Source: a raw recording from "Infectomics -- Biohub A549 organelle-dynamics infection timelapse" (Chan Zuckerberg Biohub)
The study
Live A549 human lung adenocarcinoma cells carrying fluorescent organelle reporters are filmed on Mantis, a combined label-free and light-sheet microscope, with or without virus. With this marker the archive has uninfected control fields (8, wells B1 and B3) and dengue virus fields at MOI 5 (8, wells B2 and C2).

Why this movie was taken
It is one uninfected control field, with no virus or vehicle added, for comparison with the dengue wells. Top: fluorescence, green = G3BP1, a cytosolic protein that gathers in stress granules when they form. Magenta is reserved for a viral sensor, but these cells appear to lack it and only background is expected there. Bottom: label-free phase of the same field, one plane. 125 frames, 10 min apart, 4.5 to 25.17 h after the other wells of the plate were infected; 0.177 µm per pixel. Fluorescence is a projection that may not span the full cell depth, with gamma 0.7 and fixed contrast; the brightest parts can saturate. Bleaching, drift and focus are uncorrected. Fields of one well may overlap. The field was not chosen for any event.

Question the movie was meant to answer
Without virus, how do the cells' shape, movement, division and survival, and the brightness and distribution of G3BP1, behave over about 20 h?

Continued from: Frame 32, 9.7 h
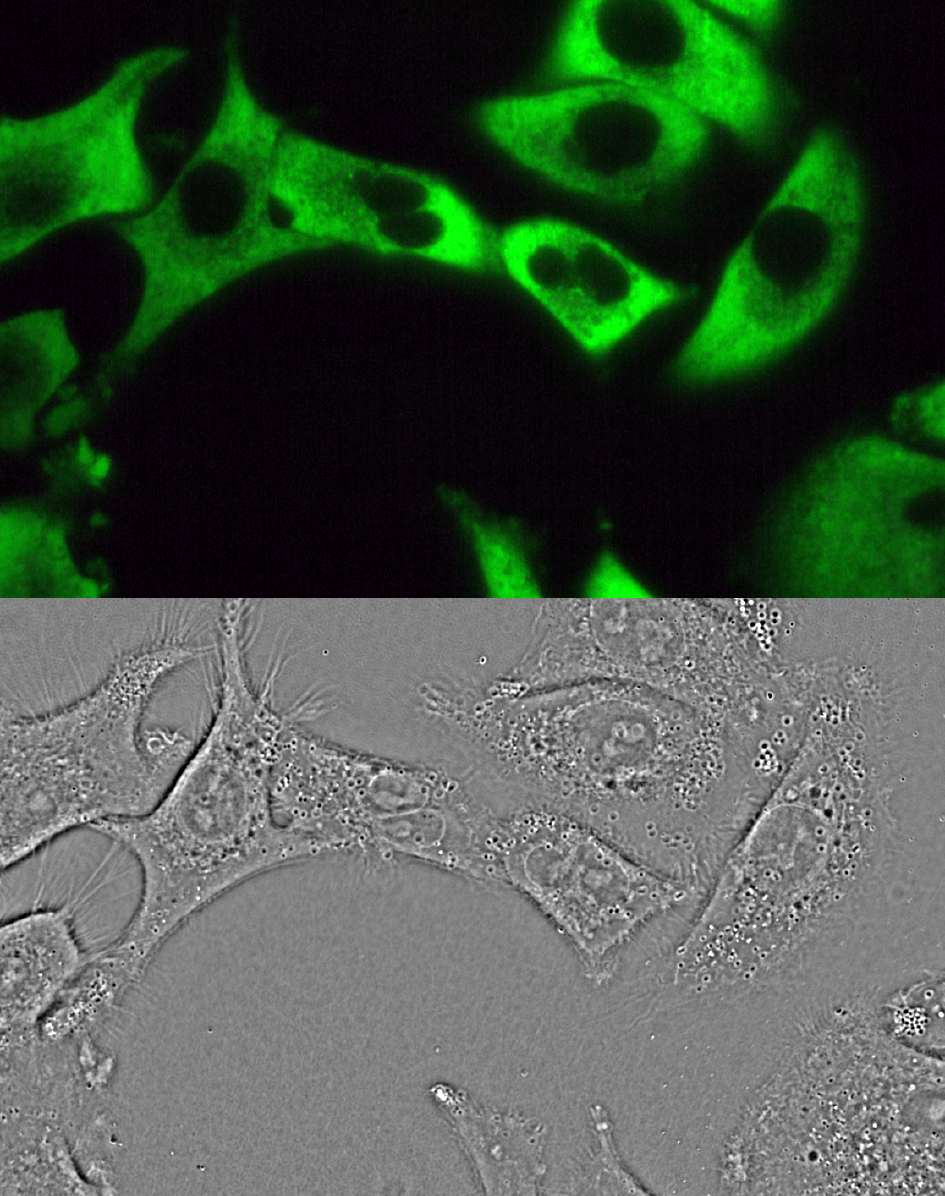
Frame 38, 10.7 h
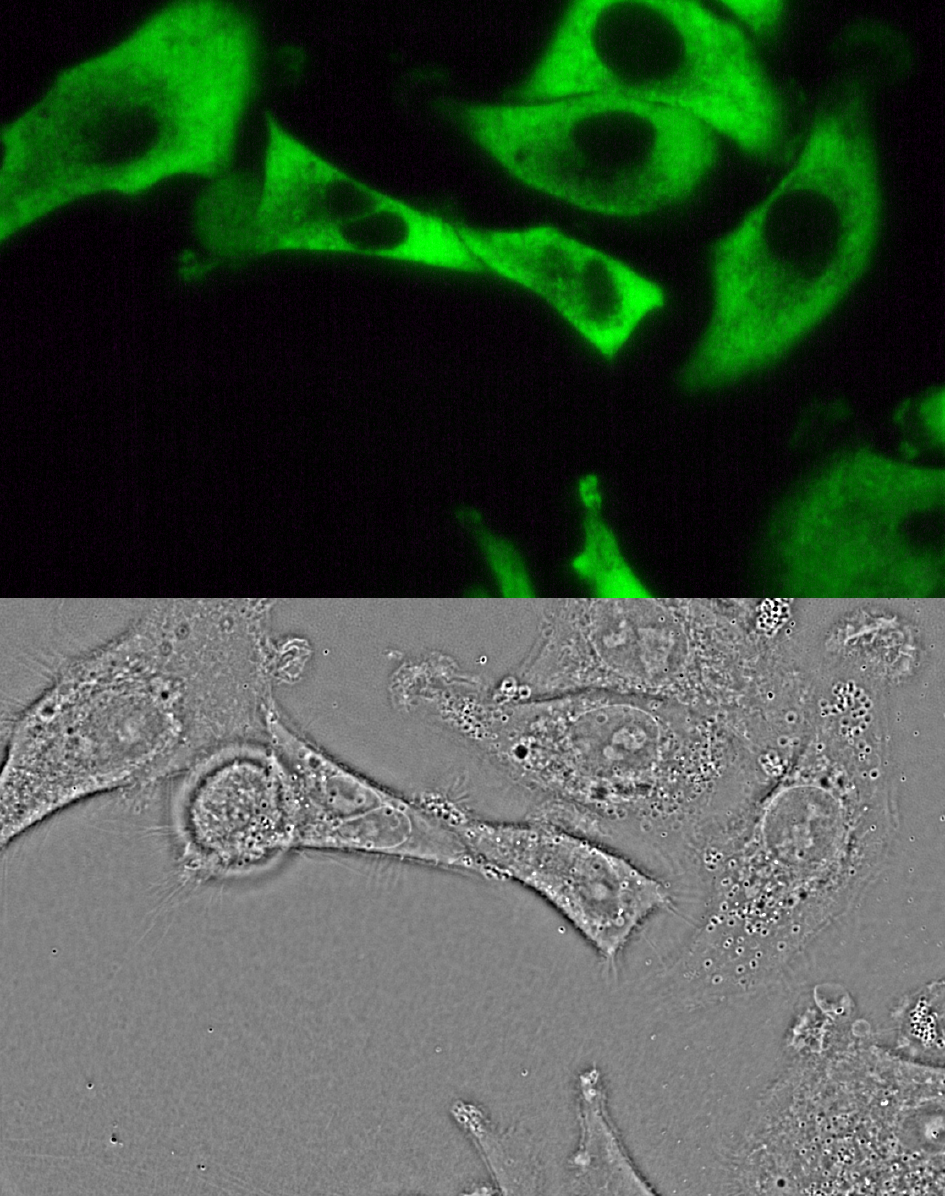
The formerly elongated cell is probably entering mitosis. It stays spread, with a G3BP1-free nucleus, until 10.3 h, while its long rear process loses the lower neighbour and thins. By 10.5 h that process has shortened by some 40 µm and the cell has rounded to about 17 µm, trailing retraction fibres. In other cells, mitotic entry disassembles adhesions [PMC9106588] and stiffens the cortex, and nuclear envelope breakdown lets cytosolic proteins mix. Here nuclear exclusion of G3BP1 is lost in the same 10 min, and phase shows a rounded, haloed cell. Its 7.7 h compaction was only thickening, so tail recoil or detachment remains possible; no chromosomes or division are visible yet. G3BP1 stays even and dim, perhaps because the taller cell exceeds the projection.

The large flat neighbour advances a broad lamella toward the space being vacated, while the lower cells leave the field. The first compact cell keeps two nuclei and the sisters stay joined. Cluster and oval cells ruffle again, without stress granules.

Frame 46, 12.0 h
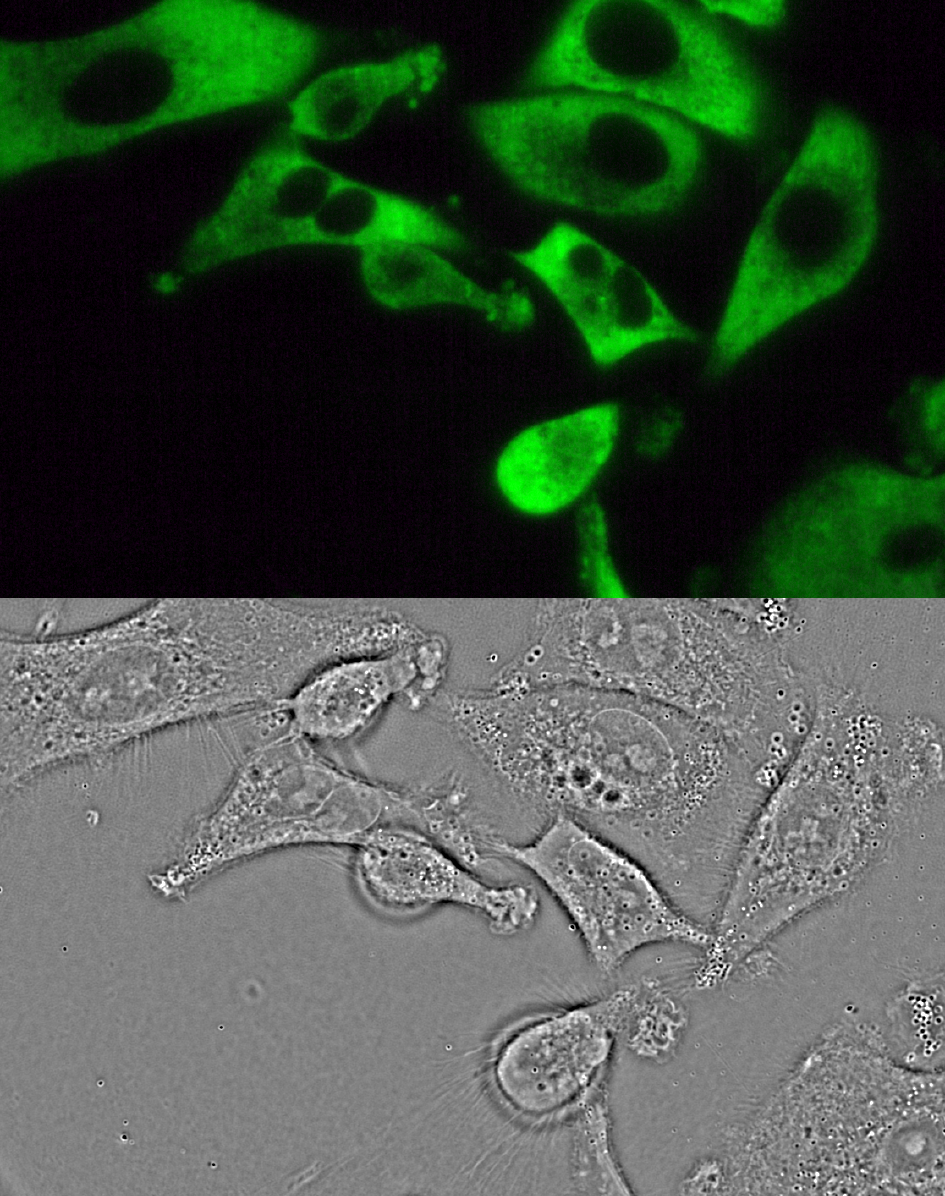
The formerly elongated cell was indeed in mitosis, and it has now divided. It is still one sphere at 10.8 h but two rounded daughters, about 16 µm apart, at 11.0 h, roughly 30 min after rounding. They then crawl apart around the first compact cell to about 33 µm, each extending a ruffled front. By 11.8 h both exclude G3BP1 from a small central compartment, which fits rebuilt nuclear envelopes and renewed nuclear transport. Without stress, division and re-spreading thus proceed without evident stress granules.

The first compact cell, still binucleate, sends a process into the vacated space. Its link to its presumed sister thins and parts after 11.5 h, leaving at most a fine strand, while the sister's opposite tip reaches the oval cell. The sister's two G3BP1-free compartments are distinct again, favouring two nuclei; its small foci persist.

A bright cell enters from below ruffling, then contracts into a teardrop trailing retraction fibres. This could be tail release or early mitotic rounding; its brightness partly reflects thickness.

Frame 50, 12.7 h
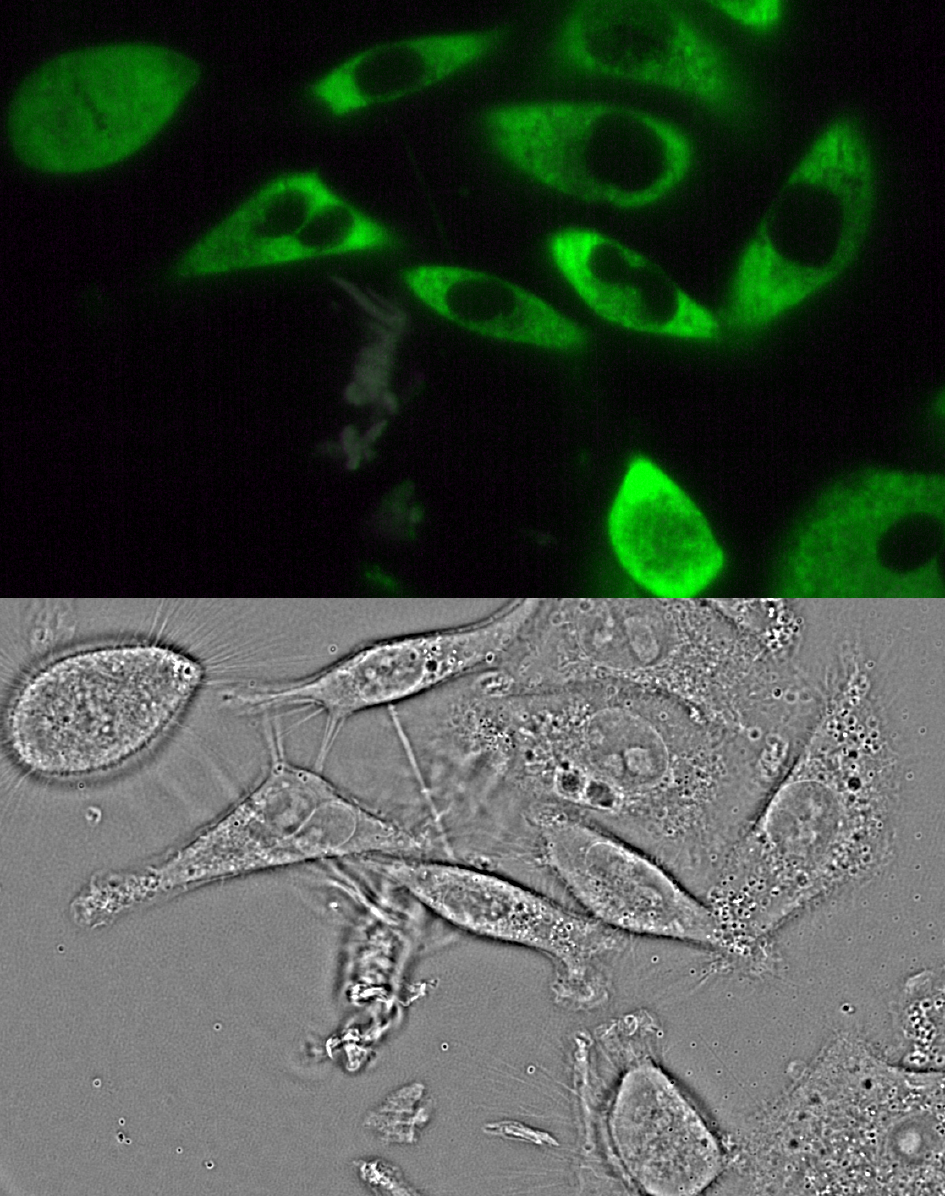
The large flat neighbour now enters mitosis. It still has a G3BP1-free nucleus at 12.3 h, when its trailing edge is already retracting. By 12.5 h that exclusion is lost, probably through nuclear envelope breakdown, and by 12.7 h the cell is a 35 µm oval trailing retraction fibres. A thin dark line crosses its even G3BP1, probably chromosomes aligning in a plate that excludes cytosolic protein. No division is visible yet.

The earlier daughters spread into spindle shapes, and their G3BP1-free nuclei become larger and sharper, consistent with chromatin decondensation and nuclear import. A straight, faintly G3BP1-containing strand of roughly 29 µm runs from the upper daughter toward the lower. It could be the stretched intercellular bridge before abscission, or a retraction fibre.

The bright cell changes direction and keeps a dim central compartment, favouring migration over mitotic rounding. The second compact cell's compartments again appear joined, so a lobed nucleus remains possible. No stress granule response appears; signal in both channels below comes from drifting debris.

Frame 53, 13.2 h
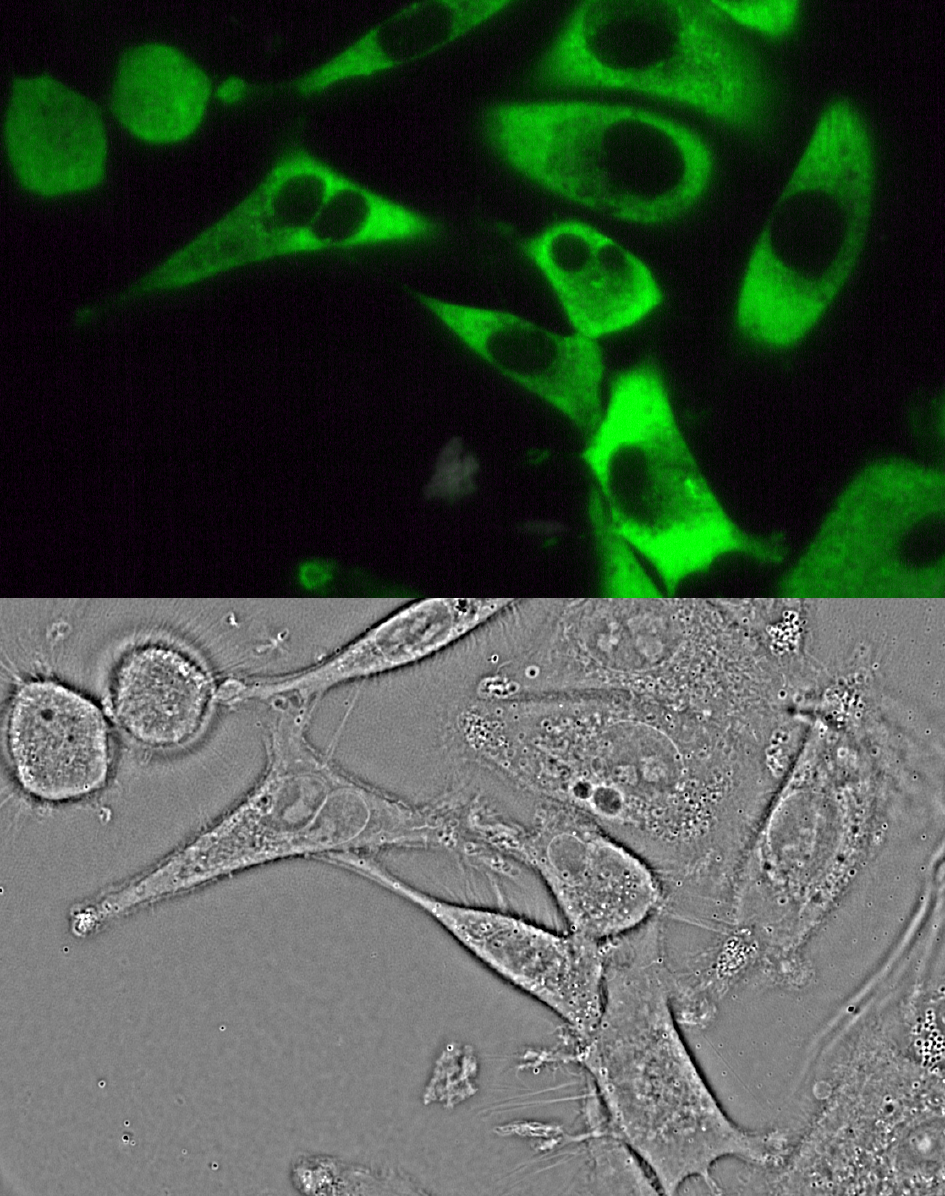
The large flat neighbour completes the mitosis it had begun. It is nearly round at 12.8 h, furrowed into two lobes at 13.0 h, and two daughters about 20 µm apart at 13.2 h. They separate roughly perpendicular to the earlier dark line, supporting its reading as a metaphase plate. Cleavage follows about 30 min after rounding, probably through actomyosin ring constriction. Neither daughter yet excludes G3BP1 from a clear nucleus, so nuclear rebuilding probably lags behind furrowing.

The strand between the earlier daughters disappears by 13.2 h as the upper one moves away, through abscission or fibre release.

The bright cell spreads upward against the lower of the earlier daughters and reveals a sharp nucleus, confirming interphase. G3BP1 specks gather beside that nucleus; an early local condensate is possible, but no field-wide stress-granule response appears. The second compact cell loses its oval neighbour, leaving retraction fibres, and shortens. Its two compartments separate again, favouring two nuclei.

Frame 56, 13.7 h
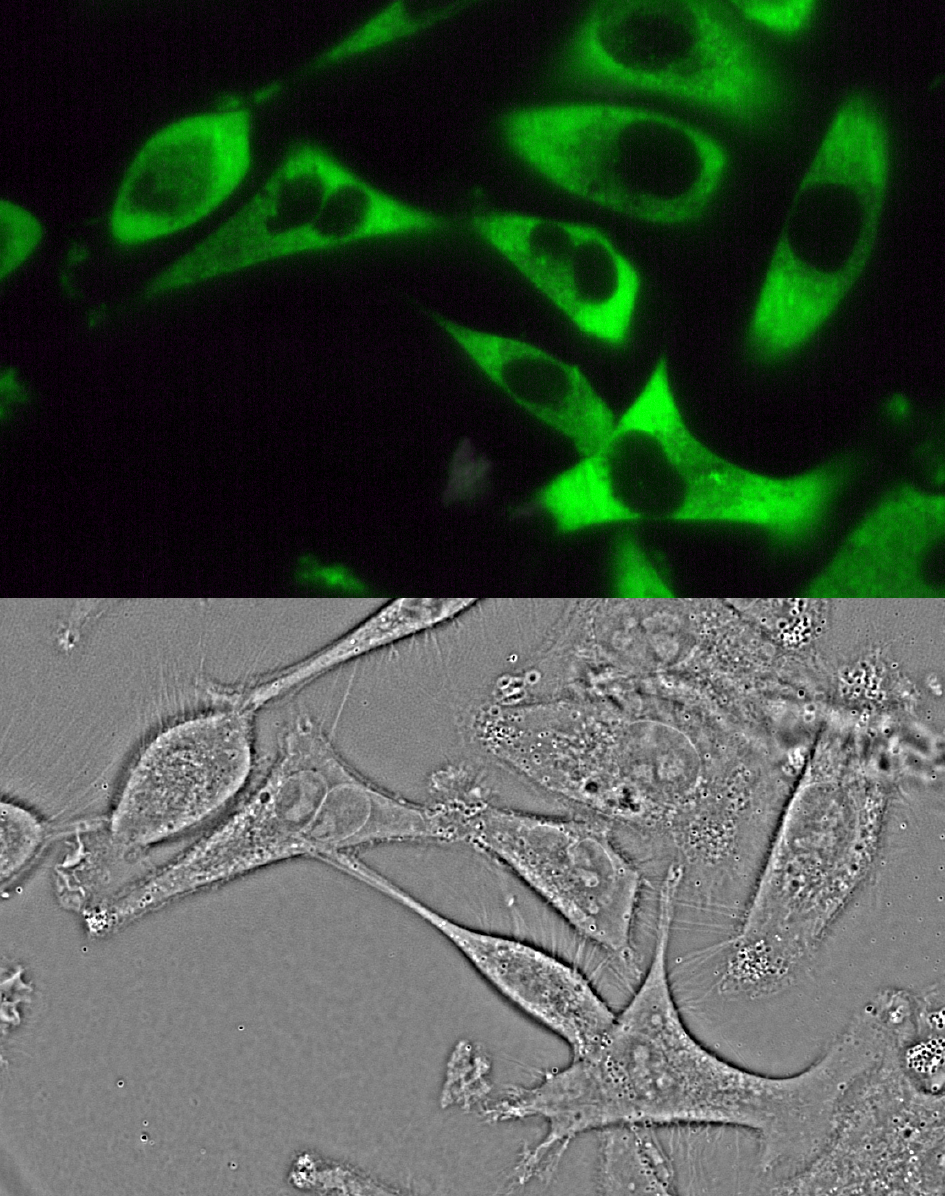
The new daughters of the large flat neighbour are leaving mitosis. The visible one turns from a sphere into a teardrop by 13.3 h and a broad spindle by 13.7 h, as cell-matrix adhesions probably re-form, while its sister moves out of the field. A faint G3BP1-poor centre appears by 13.5 h and is clearer at 13.7 h, suggesting that a sealed nuclear envelope and import are returning. Phase shows a thin link between them, either an intercellular bridge or retraction fibres.

The bright cell repolarizes sideways. After 13.3 h it sends a ruffled lamella toward the large cell beside it and pulls in its lower end. Its smooth concave edges suggest contractile tension between three anchored arms. The specks beside its nucleus persist for 30 min without spreading, arguing against a developing stress-granule response.

The second compact cell draws off the bright cell and the earlier daughter, and its new tip again meets its presumed sister, so their separation was reversible.

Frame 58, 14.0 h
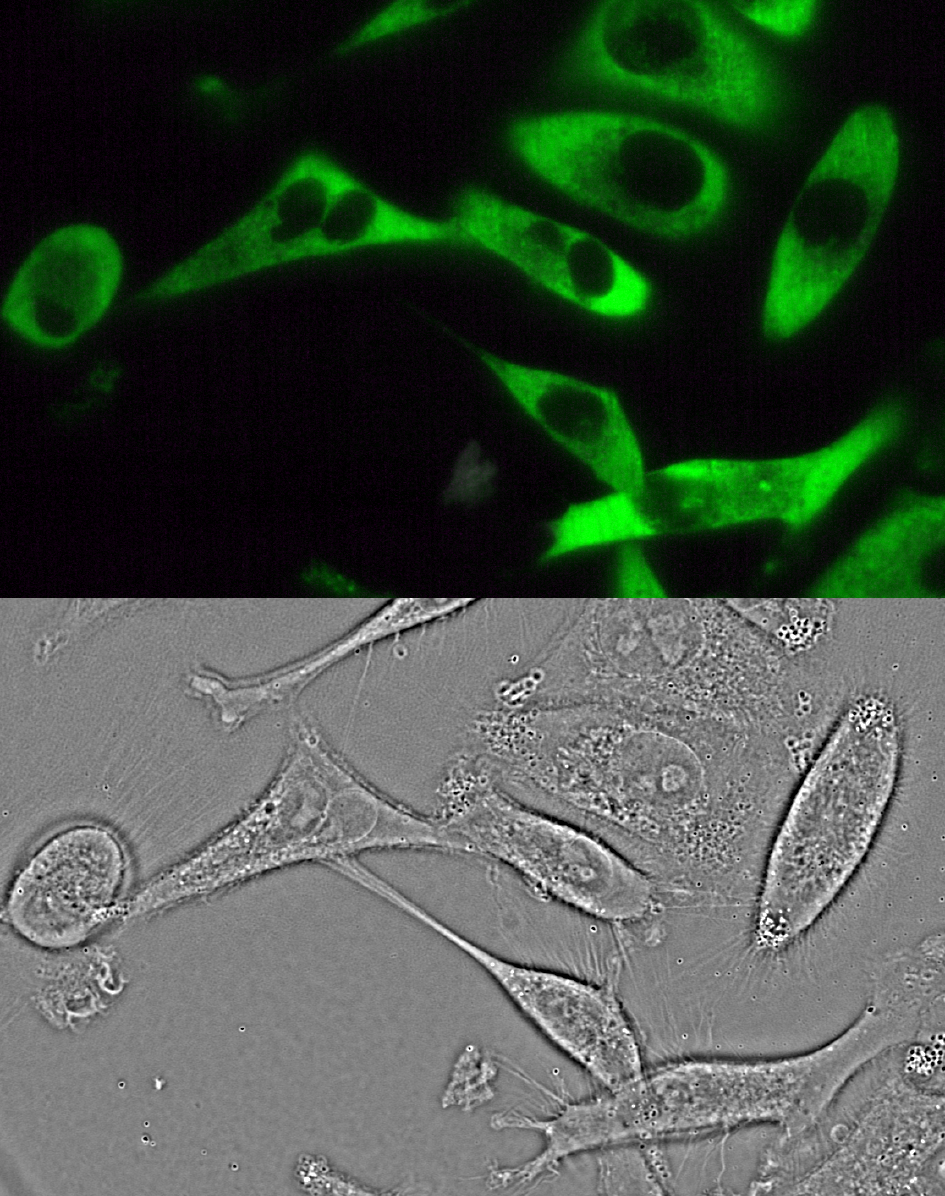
The new daughter of the large flat neighbour releases its contact with the upper cell, probably the upper earlier daughter, by 13.8 h and compacts as it moves about 28 µm toward its departing sister. That direction, along their earlier link, suggests pulling by the sister or recoil rather than leisurely crawling. Its small, eccentric G3BP1-free compartment is sharper at 14.0 h, supporting nuclear rebuilding. The upper cell's freed process ruffles and extends into the gap.

The bright cell withdraws its upward arm, first into a bright bump and then flush with its body, completing the sideways polarization. Its nuclear exclusion blurs by 13.8 h; overlap or thickening could explain this, and envelope breakdown is possible, but it has not rounded. Its few foci persist, without a field-wide stress-granule response.

The oval neighbour pulls in its thin edges, thickens in phase and exposes retraction fibres, yet keeps its nucleus, so any mitotic entry is unproven. The presumed compact sisters broaden their contact again as the second retracts its lower tip.

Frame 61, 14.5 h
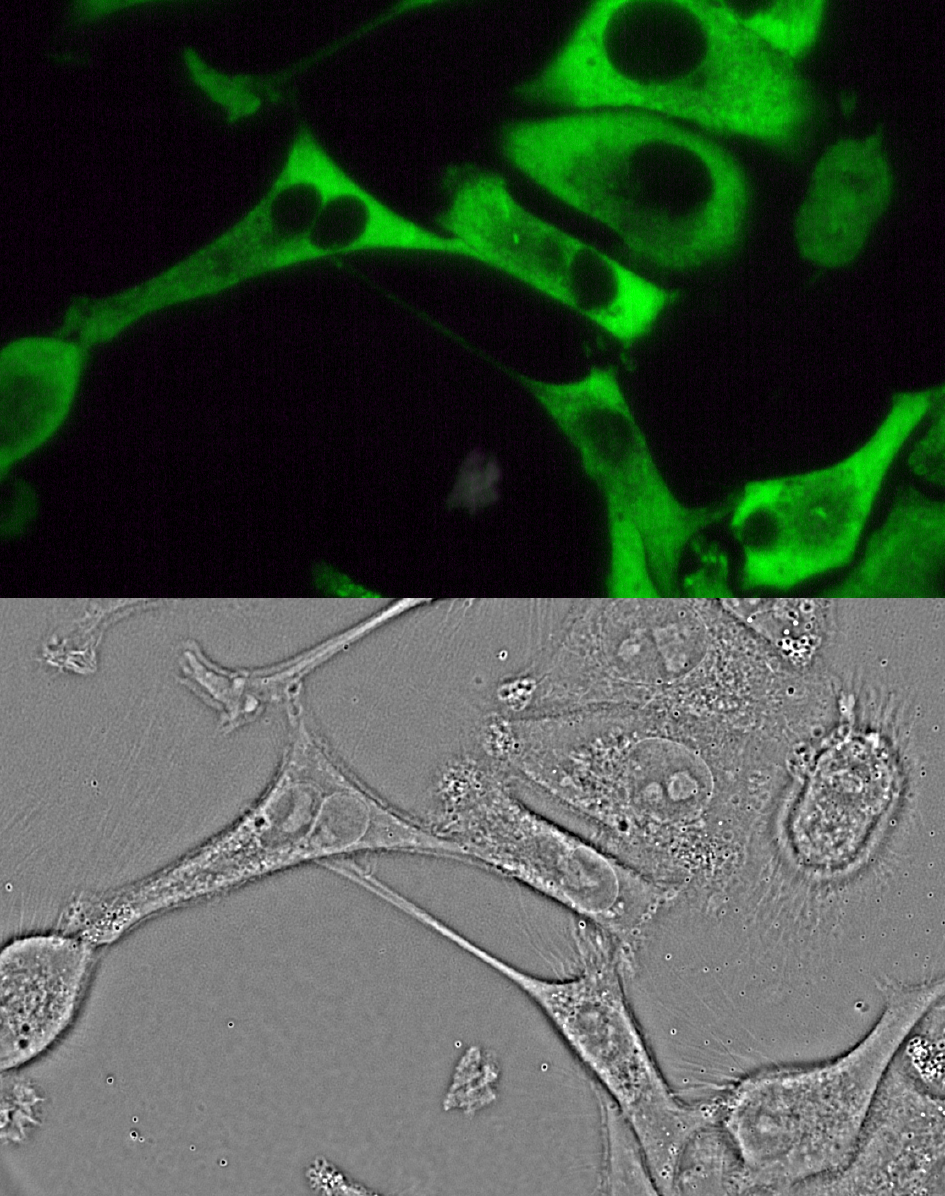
The oval neighbour enters mitosis, confirming what was unproven at 14.0 h. Within 10 min it shortens from about 46 to 29 µm and loses nuclear exclusion of G3BP1, probably through nuclear envelope breakdown. At 14.3 h a faint G3BP1-poor line crosses the cell, now nearly round and about 22 µm long, consistent with a metaphase plate. By 14.5 h it lengthens roughly perpendicular to that line and its edge roughens. This may be anaphase elongation with cortical blebbing, but no furrow or daughters are visible yet.

The bright cell reverses again. Rounded blebs or ruffles swell at its lower edge at 14.2 h, then its leftward arm withdraws some 26 µm by 14.3 h, probably through adhesion release and contraction. A G3BP1-free compartment becomes distinct, favouring overlap or thickness over envelope breakdown.

The first compact cell's process lengthens with the departing new daughter, so their contact holds. The few foci persist without becoming a field-wide stress-granule response.

